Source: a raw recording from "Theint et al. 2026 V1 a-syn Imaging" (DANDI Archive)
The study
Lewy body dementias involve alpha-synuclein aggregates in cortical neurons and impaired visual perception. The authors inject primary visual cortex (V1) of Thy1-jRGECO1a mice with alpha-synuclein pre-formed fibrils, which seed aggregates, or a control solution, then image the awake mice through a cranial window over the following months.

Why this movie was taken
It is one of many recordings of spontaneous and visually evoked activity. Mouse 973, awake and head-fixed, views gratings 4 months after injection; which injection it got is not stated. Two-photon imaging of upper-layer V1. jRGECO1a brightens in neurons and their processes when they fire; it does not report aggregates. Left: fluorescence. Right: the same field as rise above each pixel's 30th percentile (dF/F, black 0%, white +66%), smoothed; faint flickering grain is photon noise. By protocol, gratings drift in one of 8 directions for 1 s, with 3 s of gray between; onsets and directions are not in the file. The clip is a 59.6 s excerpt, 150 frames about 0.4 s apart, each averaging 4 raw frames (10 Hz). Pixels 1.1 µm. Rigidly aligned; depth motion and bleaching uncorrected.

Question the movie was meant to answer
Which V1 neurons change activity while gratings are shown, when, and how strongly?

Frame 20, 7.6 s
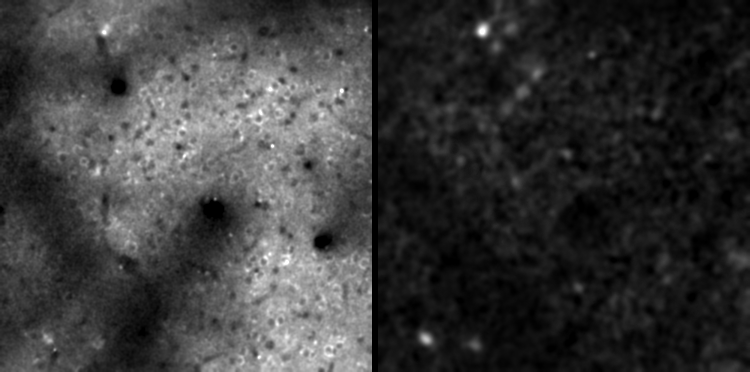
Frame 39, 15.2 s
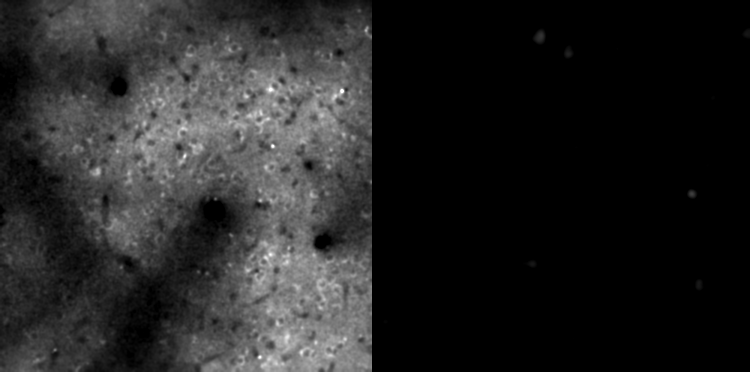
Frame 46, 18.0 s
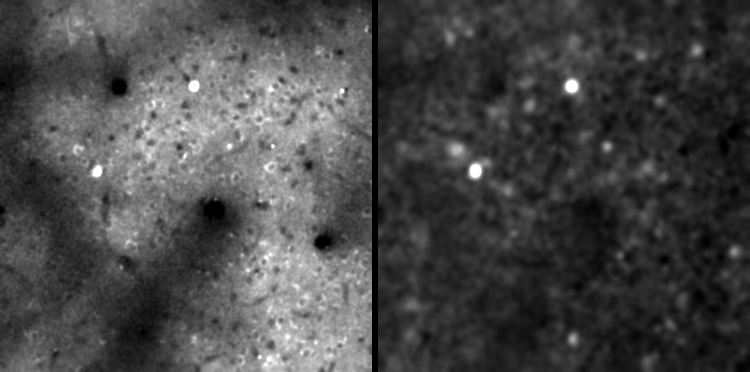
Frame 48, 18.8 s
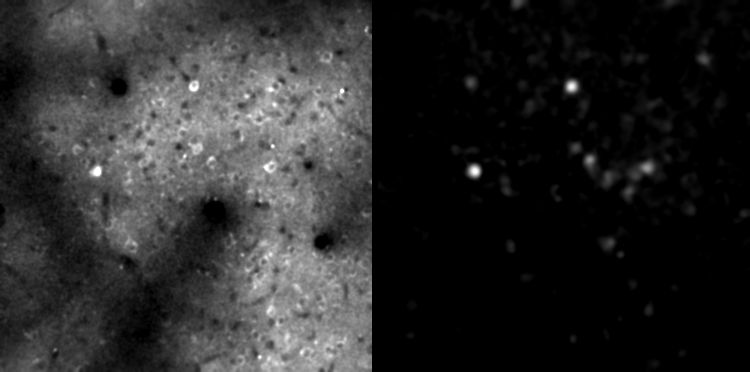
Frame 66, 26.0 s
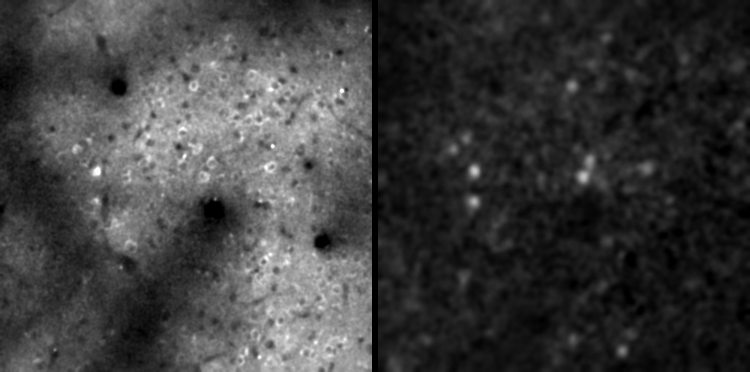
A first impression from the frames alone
The post-response neuropil trough is missing every fourth cycle, near 7, 23, 39 and 55 s. The notes record troughs near 2.8, 11.2, 15.2, 19.2, 27.2, 31.2, 35.2, 47.2, 51.2 and 58.8 s. They explicitly report none near 7 and 23 s and no deep one after 38.4 s, and none is listed near 55 s. These missing slots lie 16 s apart. The slots near 3, 19, 35 and 51 s all have a trough. If directions step regularly by 45 degrees, 16 s is a half turn, which returns the same orientation. The shared pause would then depend on the stimulus and not simply follow any strong burst, since the left cell's strong 38 s burst lacks it. The match is imperfect: the trough is also absent at 43.2 s, and extra ones occur at 28.0 and 56.4 s.

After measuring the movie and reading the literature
Missing brain-signal dips do not follow the grating
In one minute of recording from a mouse watching gratings, the background dip after each response was absent on every fourth trial, but none of three other grating recordings clearly repeated this, including one of the same brain area, so chance or a changing brain state is more likely than an effect of grating orientation.

First, what is missing: grating directions, running and pupil are not in the files, and only 600 of 1500 raw frames are available. The direct test of stimulus dependence cannot be run; I used the cells to infer repeats of the stimulus.

The pattern is in the pixels of one clip. Neuropil follows a 4 s rhythm, peaking at 2.0-2.4 s and dipping at 2.8-3.6 s. In 4 of 4 named slots (near 7, 23, 39, 55 s) there is no dip below -5%, against 1 of 11 other trials, at 43 s. Modulo-4 position explains 58-81% of depth variance, whole-field without masks included. The pattern was chosen from this clip; searching periods 2-6 gives p 0.008-0.145, and at a -7% threshold it is not exceptional (0.15). The dips span the field, without excess lateral shift and not purely additive; depth motion is not excluded. Processing did not make them, but a 15-trial excerpt makes chance patterns easy.

The orientation reading fails its available tests. If trials 16 s apart shared orientation, they should activate similar cells. They do not: lag-4 similarity is -0.14, and the trough-free trials form two unlike pairs. Repetition every eight trials is supported in the grating movies, although it depends on the response window and one black-screen movie reaches p 0.01-0.04 at 3 of 10 phases.

The second recording of the same field aligns at a four-trial shift (p 0.002-0.006; 8 of 9 windows; 97.5% of resamplings). The predicted slots then have troughs of -5.1, -5.7, -7.4 and -8.1%: 0 of 4 trough-free. Two other mice show no modulo-4 pattern (p 0.34, 0.72). Black-screen movies have equally deep dips.

Several measurements go the other way. Depth correlates at lag 4 (0.51, p 0.026) and, as a trend, at lag 8 (0.47, p 0.087), and same-slot depths tend to agree (p 0.078). The second recording has borderline modulo-4 structure of its own (p 0.053), and at the runner-up alignments its predicted slots would be shallower by 1.9-2.8%. It also samples partly different cells. A two-direction effect therefore keeps about 12%.

I favour variable, perhaps state-dependent, neuropil dips around a real evoked rhythm, patterned by chance; cause and state are untested. This holds for one mouse and one clip. The source paper could not be opened. The nearest paper opened, PMC5519560, already describes coherent, state-dependent, grating-driven neuropil in mouse V1. Nothing new is established.

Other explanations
(a) ORIENTATION, repeating every 16 s: about 6%. For: modulo-4 fit, depth lag-4 r 0.51. Against: 16 s trials activate unlike cells; fails at the best alignment in the same field. Assumes a 45-degree step order, which is not documented. (b) Two particular DIRECTIONS (slots 1 and 5 of 8): about 12%. For: both repeats of each are shallow; lag-8 depth r 0.47 (p 0.087); same-slot trend p 0.078. Against: not seen in the aligned recording (0 of 4 slots trough-free at -5%). The two recordings share vessels but partly different cells (high-pass r 0.32), and alignment is statistical. (c) Refractory pause set by the preceding peak: weak, r -0.35 over 15 trials; 38 s and 42 s peaks lack troughs. Under 5% as a sole cause. (d) Depth motion, light or laser change: about 7%. For: dips are field-wide, larger fractionally in dim regions. Against: no excess lateral shift, not purely additive; depth motion was not separately measurable.

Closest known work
PMC5519560 (opened in part) is the nearest paper opened: neuropil in mouse V1 layer 2/3 responds to gratings, is spatially coherent to at least 200 um (noise correlation about 0.67 awake), varies with brain state, and discriminates perpendicular gratings. Same: coherent field-wide neuropil signal during gratings, with stimulus and state parts. Differs: OGB/GCaMP6s, not jRGECO1a; the passages read give no post-response trough depending on trial identity. What is left as new: only the every-fourth-trial absence in one clip, which did not replicate. PMC6510533 (abstract only): ongoing bilateral fluctuations explain much evoked-response variability (widefield). PMC8643497 (abstract only): cortical circuit dysfunction after alpha-synuclein seeding; nothing on this in its abstract.

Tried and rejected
Vessel-lumen light-leak test: uninformative, lumens clipped. Mantel test of somatic similarity against depth similarity: r 0.09, p 0.15. Raw neuropil residual repeat in main: 4 cycles 0.03 (p 0.17), 8 cycles 0.13 (p 0.11). The same measure gave p 0.003-0.03 at lags 2, 3 and 5 in rec_16235878 and p 0.02 at lag 8 in a black-screen movie, so isolated small p values occur at meaningless lags. The 32 s frame-lag peak was top in 3 of 4 grating movies; in rec_16235714 it ranked fourth, behind 48, 47.6 and 44 s. rec_16235714 had lag-4 somatic p 0.049 at one phase, not stable across phases. Neuropil residual cross-correlation at the alignment shift: 0.16, rank 4 of 80, so a weak shared stimulus part is possible. Same-slot depth repeat in the three other grating movies: p 0.41, 0.21, 0.49. Cross-mouse alignment of stimulus order was not attempted. Processing: one field-wide fluctuation survives all masks and raw whole-field averaging, so masking, smoothing or dF/F did not create the troughs; 4-frame averaging (0.4 s) cannot create a 16 s pattern, but the 59.6 s excerpt (15 trials of a 150 s file) makes a chance pattern easy.

